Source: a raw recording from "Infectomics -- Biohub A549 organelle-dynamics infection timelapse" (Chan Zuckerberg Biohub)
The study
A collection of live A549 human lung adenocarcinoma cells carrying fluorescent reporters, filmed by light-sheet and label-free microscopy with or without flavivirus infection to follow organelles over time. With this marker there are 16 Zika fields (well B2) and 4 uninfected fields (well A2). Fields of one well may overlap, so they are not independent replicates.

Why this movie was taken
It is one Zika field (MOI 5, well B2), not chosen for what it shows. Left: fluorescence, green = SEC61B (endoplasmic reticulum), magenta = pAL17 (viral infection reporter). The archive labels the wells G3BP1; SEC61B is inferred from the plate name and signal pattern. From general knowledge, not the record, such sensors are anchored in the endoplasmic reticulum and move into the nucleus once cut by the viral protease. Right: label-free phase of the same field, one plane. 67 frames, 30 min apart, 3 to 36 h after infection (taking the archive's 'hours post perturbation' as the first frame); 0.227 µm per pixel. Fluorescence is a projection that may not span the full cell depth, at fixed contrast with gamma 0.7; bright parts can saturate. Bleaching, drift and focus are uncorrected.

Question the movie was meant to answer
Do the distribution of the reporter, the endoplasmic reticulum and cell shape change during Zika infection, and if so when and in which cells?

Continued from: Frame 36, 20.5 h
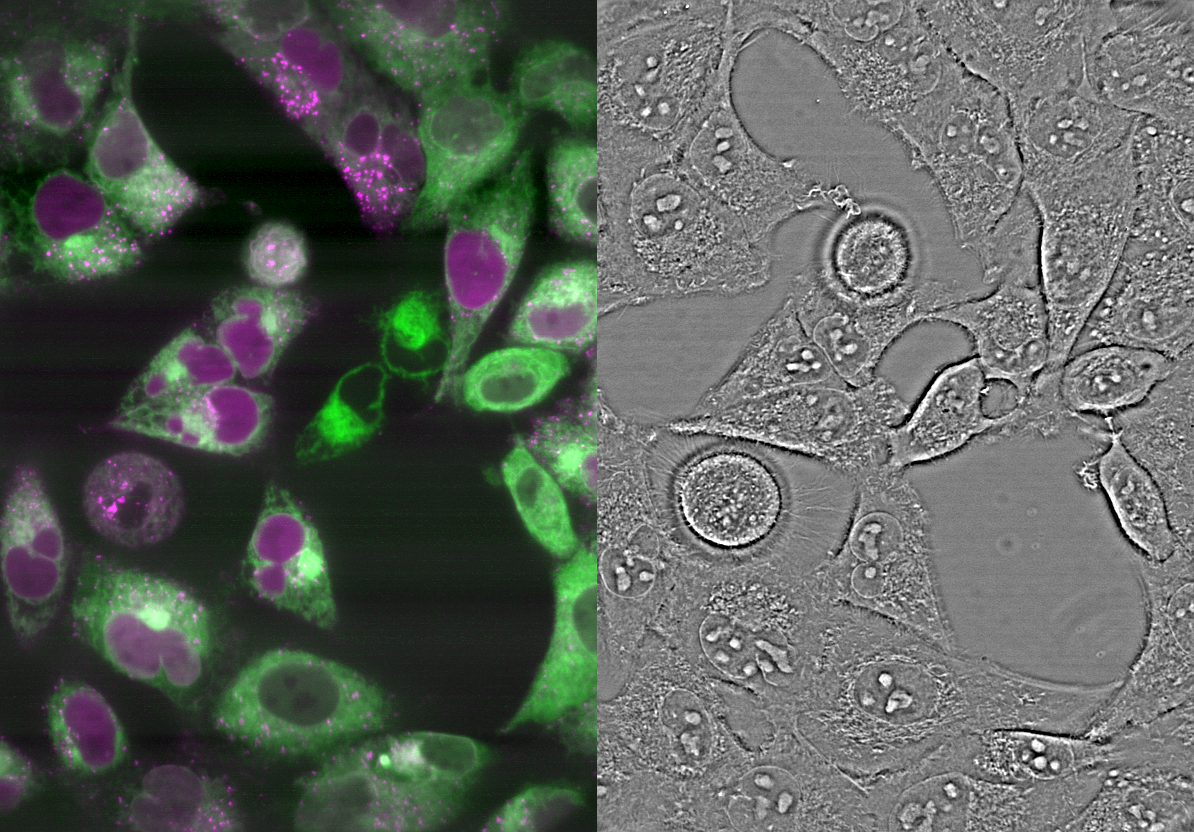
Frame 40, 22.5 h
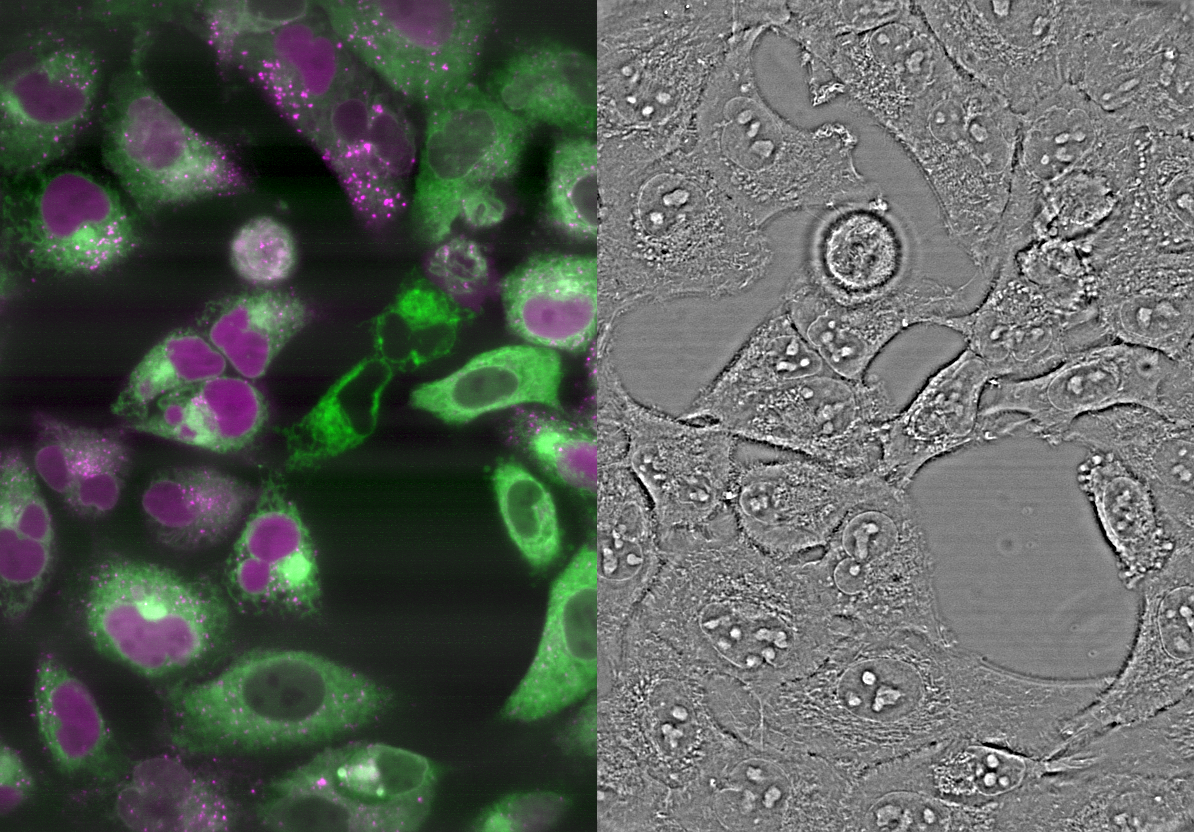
Two reporter-rich cells divide, each showing again how mitosis resets pAL17 location without infection. The sphere below the central chain furrows by 21.0 h with blebs at its poles, a common way for dividing cells to relieve cortical pressure, and is two daughters by 21.5 h. Their nuclei are at first reporter-poor, with puncta clustered nearby, then refill with pAL17 over the next hour, as expected if re-forming envelopes import a pre-existing soluble pool. Right of the bright SEC61B pair, an elongated cell loses its nuclear pAL17 by 21.0 h, rounds with ER sheets around a cleared centre, and becomes two blebbing bodies by 22.5 h.

The bright SEC61B daughters spread their packed ER into looser networks, so that compaction was at least partly post-mitotic; their nuclei stay nearly reporter-free. Juxtanuclear patches persist elsewhere. The cell left of the upper gap spreads while its nuclear pAL17 appears modestly stronger, but thinning of overlying ER could explain this. The isolated sphere remains intact and undivided after about 14.5 h.

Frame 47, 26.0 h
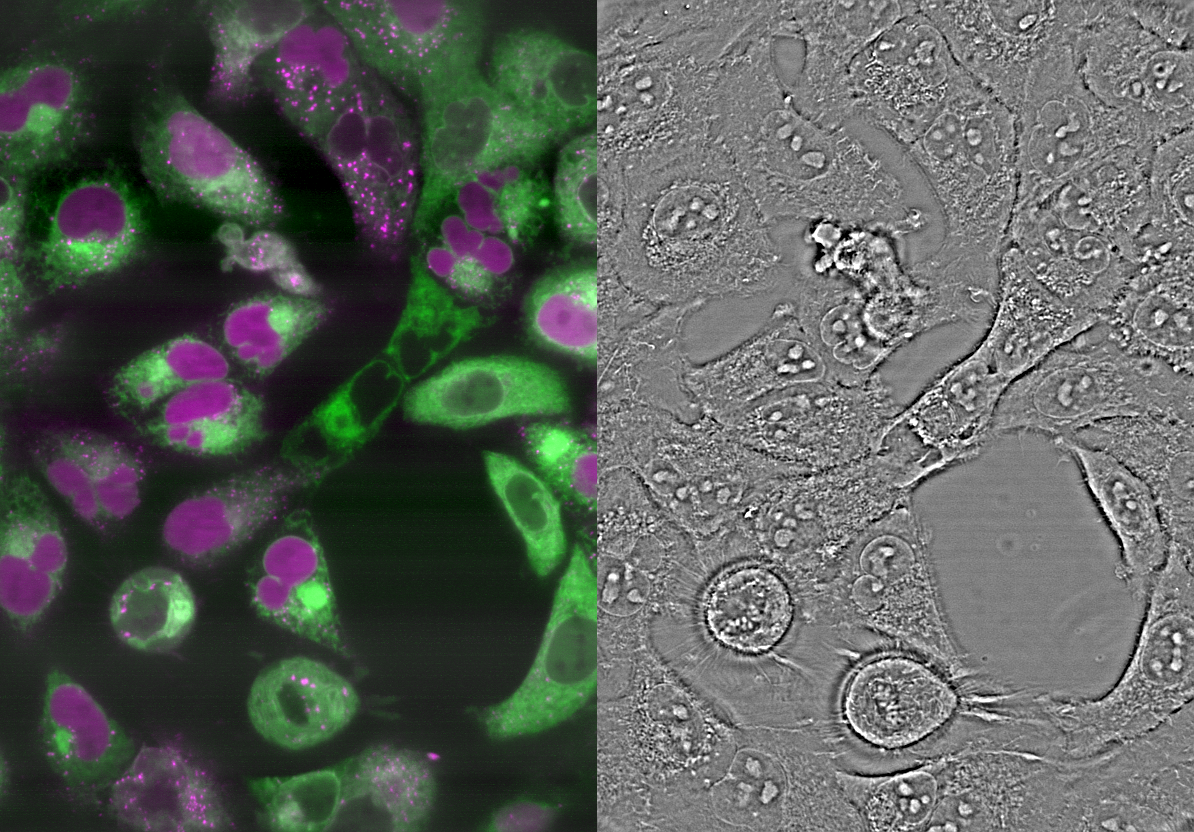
The isolated sphere dies. It bulges and clefts from 23.0 h, is oval by 25.0 to 25.5 h, then collapses by 26.0 h into a shrunken, blebbed body, about 18 h after rounding. Prolonged mitotic arrest ending in death would fit, but one cell cannot tie it to Zika.

The lower-left cell with the indented nucleus and its SEC61B-positive neighbour below, which has few puncta, both retract by 25.0 h and are spheres by 26.0 h, probably entering mitosis. The former loses its nuclear pAL17 by 24.5 h as its envelope opens, while its SEC61B patch persists at first and then spreads into a lateral crescent. Such a patch therefore does not prevent mitotic entry, and need not be a stable viral compartment.

The recently divided pair refills its nuclei with pAL17 by 23.5 to 24.0 h; several compartments resolve, suggesting lobing or imperfect chromosome segregation. In cells that have not divided during the movie, nuclear pAL17 also keeps rising: the lowest chain cell, with its compact patch, and the right-margin cell, with no fresh division to explain it, remain the best infection candidates. In the lower bright-SEC61B daughter, ER condenses into a small ring-like mass beside a nucleus still nearly reporter-free, leaving a sparse outer zone. With so little pAL17 overall, this cell cannot report protease activity.

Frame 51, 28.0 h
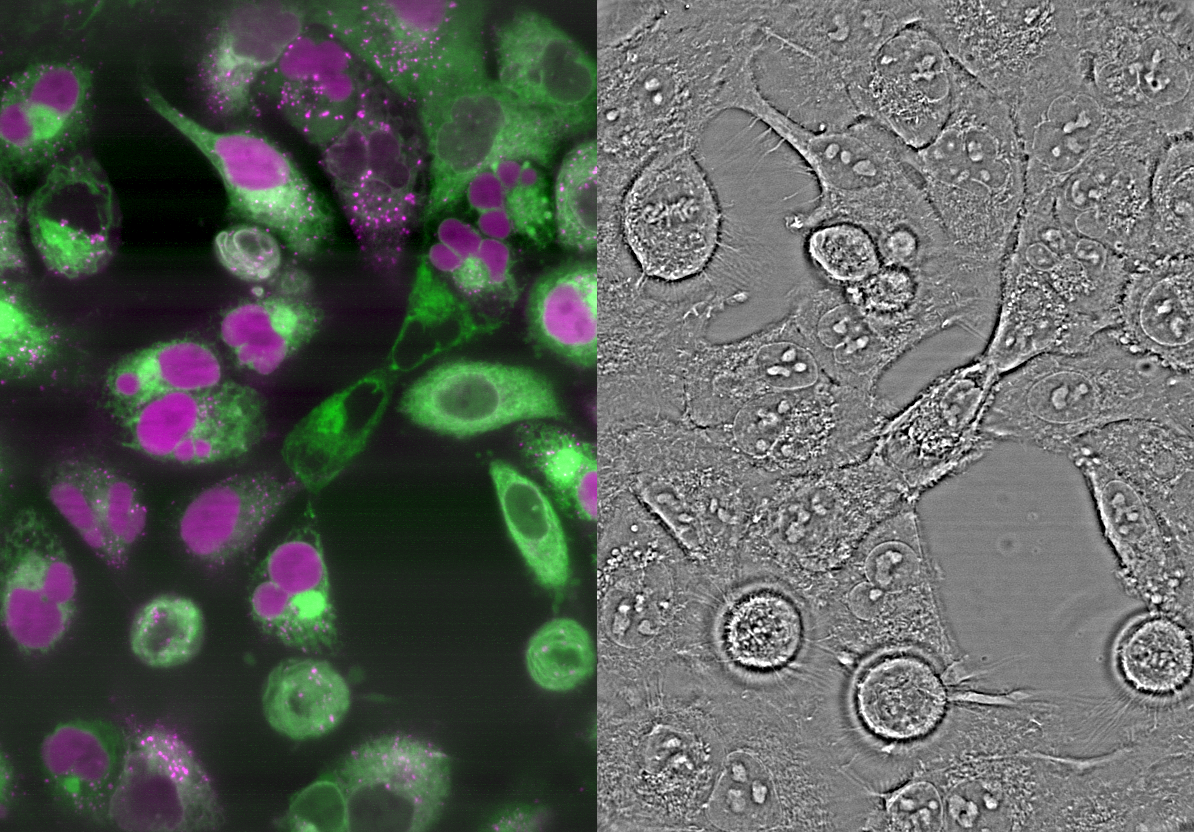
Mitosis now looks slow in some cells. The two lower spheres, round since 26.0 h, still have not divided, whereas earlier dividers usually split within about 1.5 h of rounding. SEC61B still encloses a cleared centre in each, so mitotic delay is plausible, but the isolated cell's long rounding and death make arrest worth watching; one infected field cannot implicate Zika.

Two more cells round up. Left of the upper gap, a nucleus intact at 27.0 h loses its pAL17 pool by 27.5 h; by 28.0 h phase shows a band resembling a metaphase plate. Its SEC61B patch persists at one side, so perinuclear ER need not disperse for mitosis. The SEC61B-rich cell at the lower right margin becomes a sphere by 27.5 h.

The dead cell resolves into rounded bodies, one with layered membranes. In the central chain, one patch loosens into a coarse meshwork while a small compartment, possibly a micronucleus, gains pAL17. The narrowing gap-edge cell's nuclear pAL17 strengthens steadily without division. SEC61B signal over the same nucleus does not rise, so simple thickening is unlikely to explain it; cleavage, new reporter or greater import remain.

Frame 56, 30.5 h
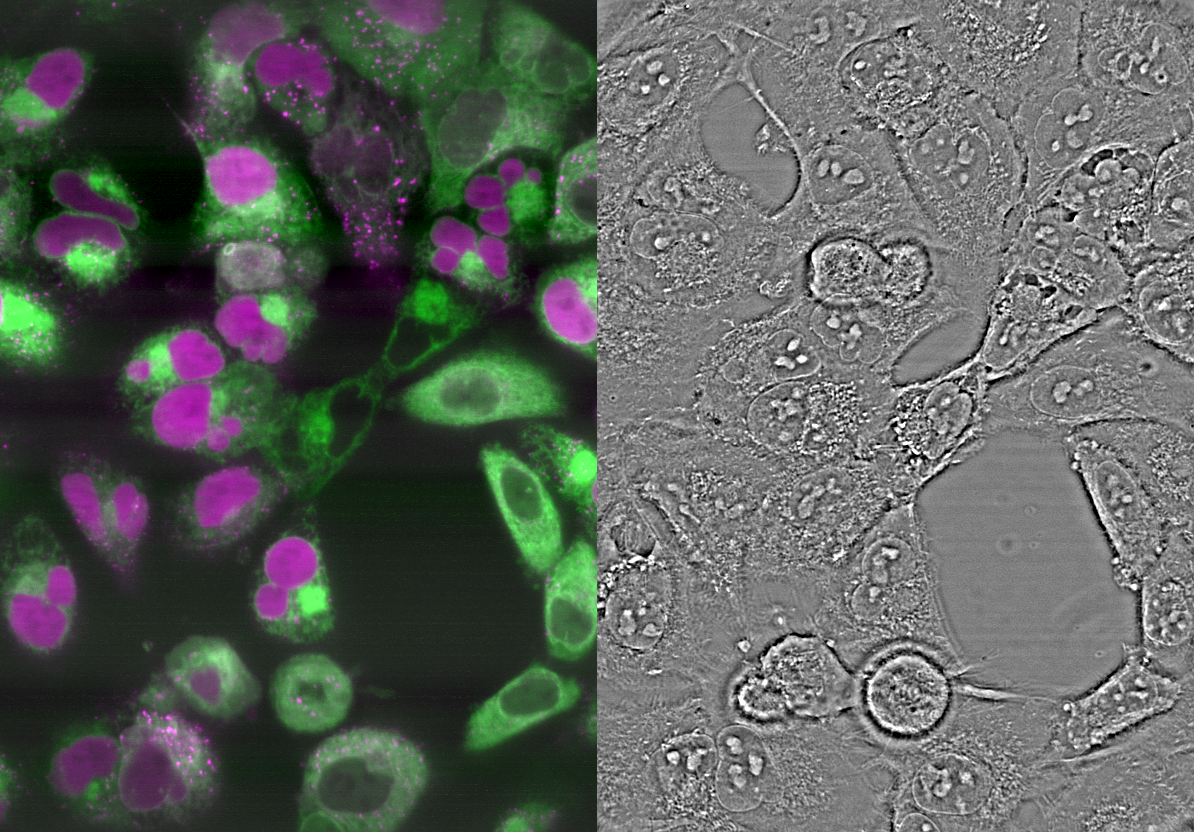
Mitosis now has different outcomes. The cell left of the upper gap divides by 28.5 h amid blebbing, and the SEC61B-rich cell at the right margin separates by 29.0 h, so both divide promptly. In the first pair, re-formed nuclei refill with pAL17 while SEC61B gathers on their outer sides, favouring inheritance and post-mitotic ER packing over new viral remodelling. The second pair's nuclei stay reporter-poor.

The left lower sphere stays round until 29.5 h, blebs into two lobes by 30.0 h, then shows one clear pAL17-positive nucleus in an irregular body. It has probably left mitosis after delay; failed cytokinesis, or a second daughter out of view, remains possible. Its neighbour is still round after about 4.5 h.

In the upper strongly SEC61B-positive daughter, the ER contracts into a compact mass beside a sparse zone, repeating its sister's change. Phase shows featureless clear spaces opening here and in a neighbouring lobed cell, between the granular cell body and its outer rim. Retraction of the cell body would produce such spaces; vacuoles are possible but not shown. The gap-edge cell becomes more compact, yet SEC61B over its nucleus stays flat while its nuclear pAL17 keeps rising, to more than three times its 18 h level, so a real gain of nuclear reporter is the better reading.

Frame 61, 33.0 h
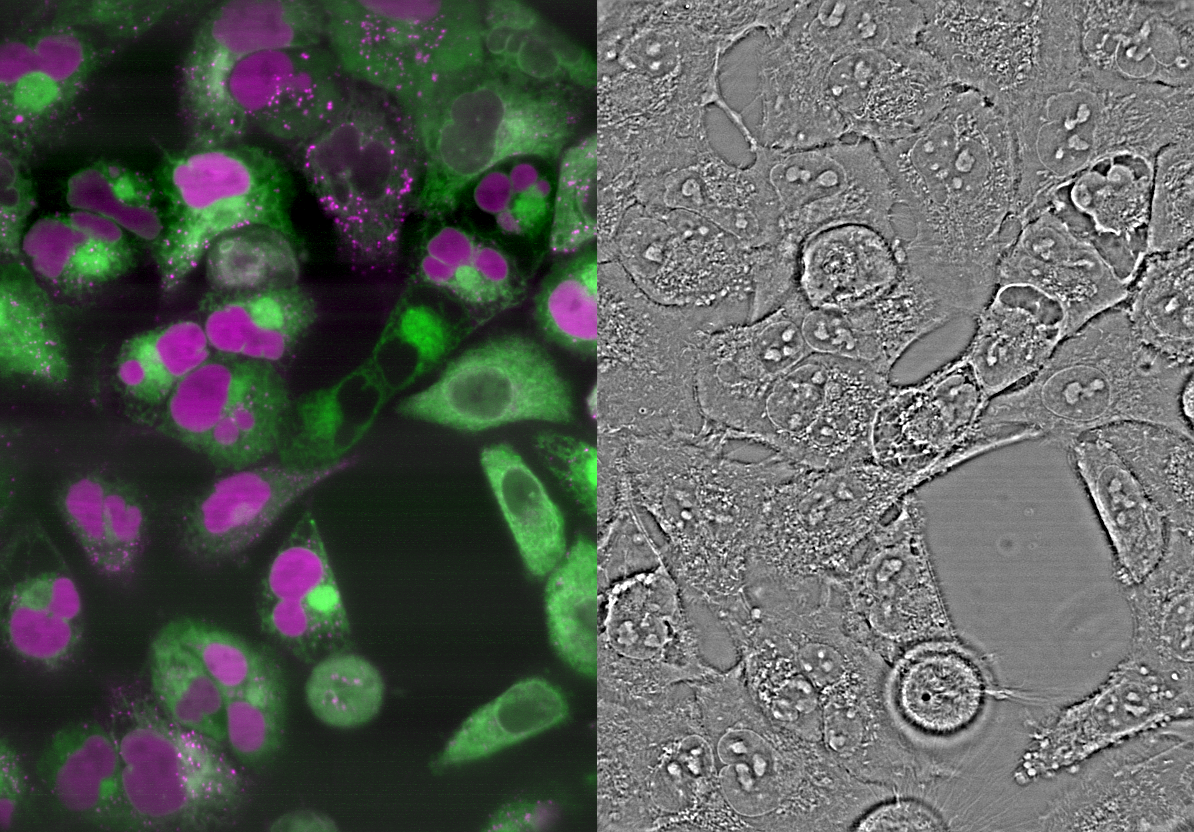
Failed cytokinesis now looks likely in the left lower cell, extending my 30.5 h reading. It resolves two pAL17-positive nuclear compartments by 31.0 h and three by 31.5 h, then spreads as one body without a visible boundary between them. Delayed mitosis with poor chromosome segregation would produce this, and could explain some other lobed nuclei here. Its neighbour stays round after about 7 h. The SEC61B-positive cell below it retracts at 31.0 h with a ragged nuclear boundary and is round by 31.5 h, then drifts mostly out of the field.

Several cells contract. In the lobed cell at upper right and the upper strongly SEC61B-positive daughter, the granular cell body draws inward and broad clear spaces open between it and the arched outer margin. In phase these spaces are as featureless as the bare gaps, so retraction, leaving gaps or very thin margins, fits better than vacuoles inside the cytoplasm; phase alone cannot settle it. The daughter's ER remains a compact mass, and both daughters' nuclei stay nearly reporter-free.

The dead cell's bodies become one swollen sphere by 32.5 h, with a neighbour's SEC61B-rich margin curving around it, possibly early engulfment.

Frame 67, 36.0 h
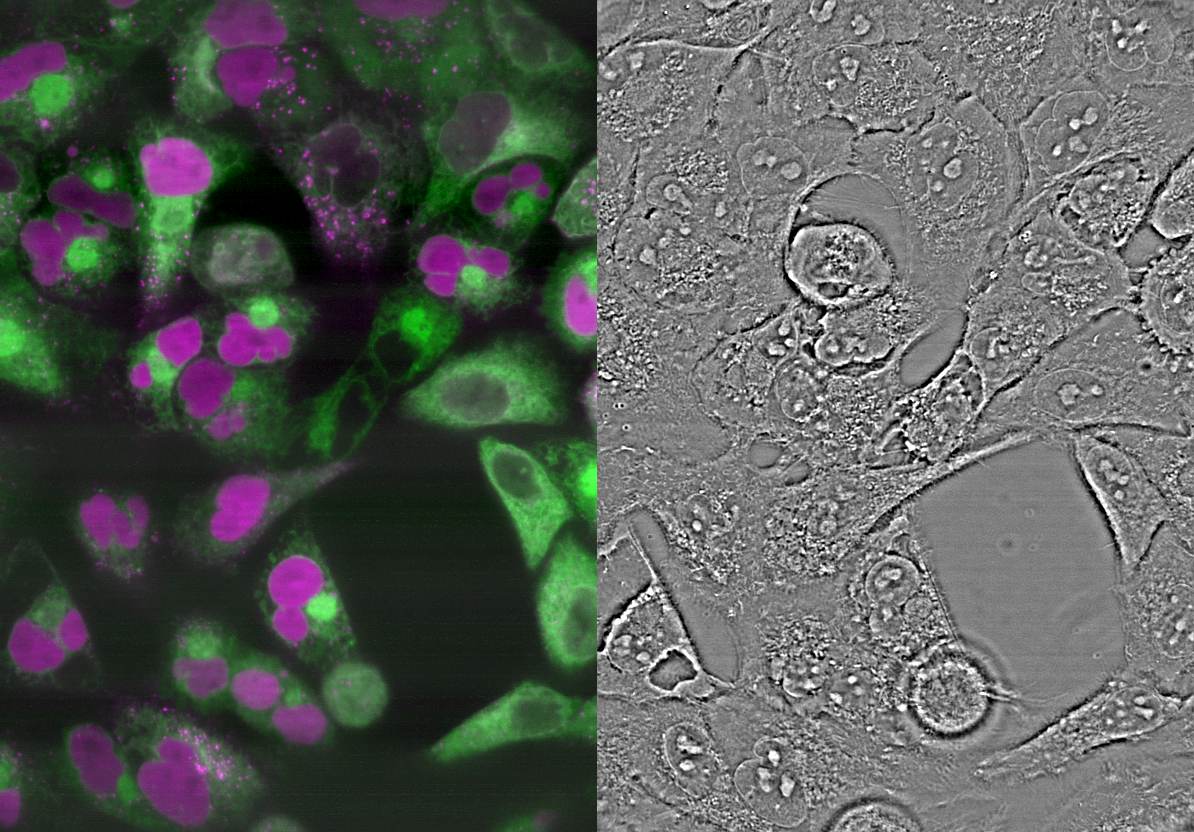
The ER collapse in the upper strongly SEC61B-positive daughter is partly reversible: its mass stays compact until about 35.0 h, then loosens by 36.0 h into a mesh around a small clear space. The large phase-clear spaces beside it and the lobed cells mostly close, as expected for gaps at shifting cell edges. The neighbour beside the dead cell narrows away from it, so engulfment has not taken place.

The first lower sphere is still undivided after about 10 h, and the SEC61B-free centre that marked it as mitotic fades after about 33 h, so arrest is giving way to slippage, death or detachment. The second, round since 31.5 h, is mostly outside the field and its fate is unclear. The multinucleate cell elongates, spacing its three nuclei without a clear boundary.

By 36 h, compact juxtanuclear SEC61B patches accompany pAL17-rich, often lobed nuclei in many cells, while several reporter-poor neighbours keep dispersed ER and still spread. Uninfected cells of the same age keep dispersed ER and dim nuclei, with almost no compact patches, so the pattern fits Zika replication and protease activity. Their nuclei are sometimes lobed or multiple too, so nuclear shape does not mark infection.

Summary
These A549 cells migrate and divide while ER membrane, marked by SEC61B, and pAL17 change location. At 3 h the ER is mostly a dispersed network, and several nuclei already hold pAL17. That early signal fades until about 16 h. In dividing cells the nuclear pool disperses as the envelope opens and returns about an hour after division (10.5 to 13 h, 21.5 to 24 h), so it behaves as a soluble protein.

From about 13 to 20.5 h, compact SEC61B patches form beside nuclei, first in the lowest cell of the central chain. From about 16 to 18 h nuclear pAL17 rises, and it strengthens to a plateau after about 31 h, with little cytoplasmic reporter left. A second field of the same well does the same; three uninfected fields do not. Zika replication with protease cleavage probably explains this, since Zika gathers ER beside the nucleus in other cells (PMC13517270, PMC7708840).

Most early divisions finish quickly, but one cell rounds at 8 h and dies by 26 h. Another divides late and becomes multinucleate by 31.5 h, and at least one remains round at 36 h.

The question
Largely yes for reporter and ER. The best cases never divide. In the lowest chain cell nuclear pAL17 rises about threefold between 13.5 and 36 h beside a patch compact by 15 h. The right-margin cell and the cell that migrates along the upper gap rise similarly from about 18 h, the latter without more SEC61B signal over its nucleus. Strong nuclear pAL17 covers about 0.2% of the field at 17.5 h and 6% at 36 h, but at most about 0.6% at any sampled time in uninfected fields. Compact SEC61B concentrations rise from about 8 to over 20, while uninfected fields fall to 0 to 3. The elongated SEC61B-rich cells beside the lower gap keep dispersed ER and dim nuclei. Cell shape does not follow clearly: most rounding is mitotic and the clear spaces in phase are probably retraction. The rise dates a visible response, not viral entry, and the uninfected fields come from one well. Reporter-poor cells may lack reporter rather than virus: reporter-free cells in another infected field also form bright ER patches.

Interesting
1. Mitosis becomes prolonged or fails in some cells. Zika can add centriole-like foci and make spindles multipolar in other cell lines (PMC5303270), but an uninfected cell here also rounds and stays round for about 5 h or more, so reporter expression or light stress could contribute. The delays are clear and the cause is unknown. Compare mitotic duration in infected and uninfected wells with a chromosome marker, then stain viral antigen.

2. Nuclear lobes often wrap around the SEC61B patch (20.5, 28 and 36 h). A growing membrane mass may indent the nucleus, but lobing is not itself viral: the lowest chain nucleus is already divided at 3 h, before its patch, and uninfected nuclei are often lobed. A patch may simply settle in an existing bay. Test with volumetric imaging of lamin, centrosomes, double-stranded RNA and NS3.

3. pAL17 puncta fade as nuclear signal rises. The SEC61B-poor cell is full of puncta at 3 and 11 h, while its daughters have bright nuclei and few puncta at 28 and 36 h. Puncta fade about as much in uninfected fields, roughly two- to threefold, without the nuclear rise. Bleaching, turnover or dilution therefore suffices, and diversion by cleavage is not shown. Test with a lysosome marker and a cleavage-resistant reporter.

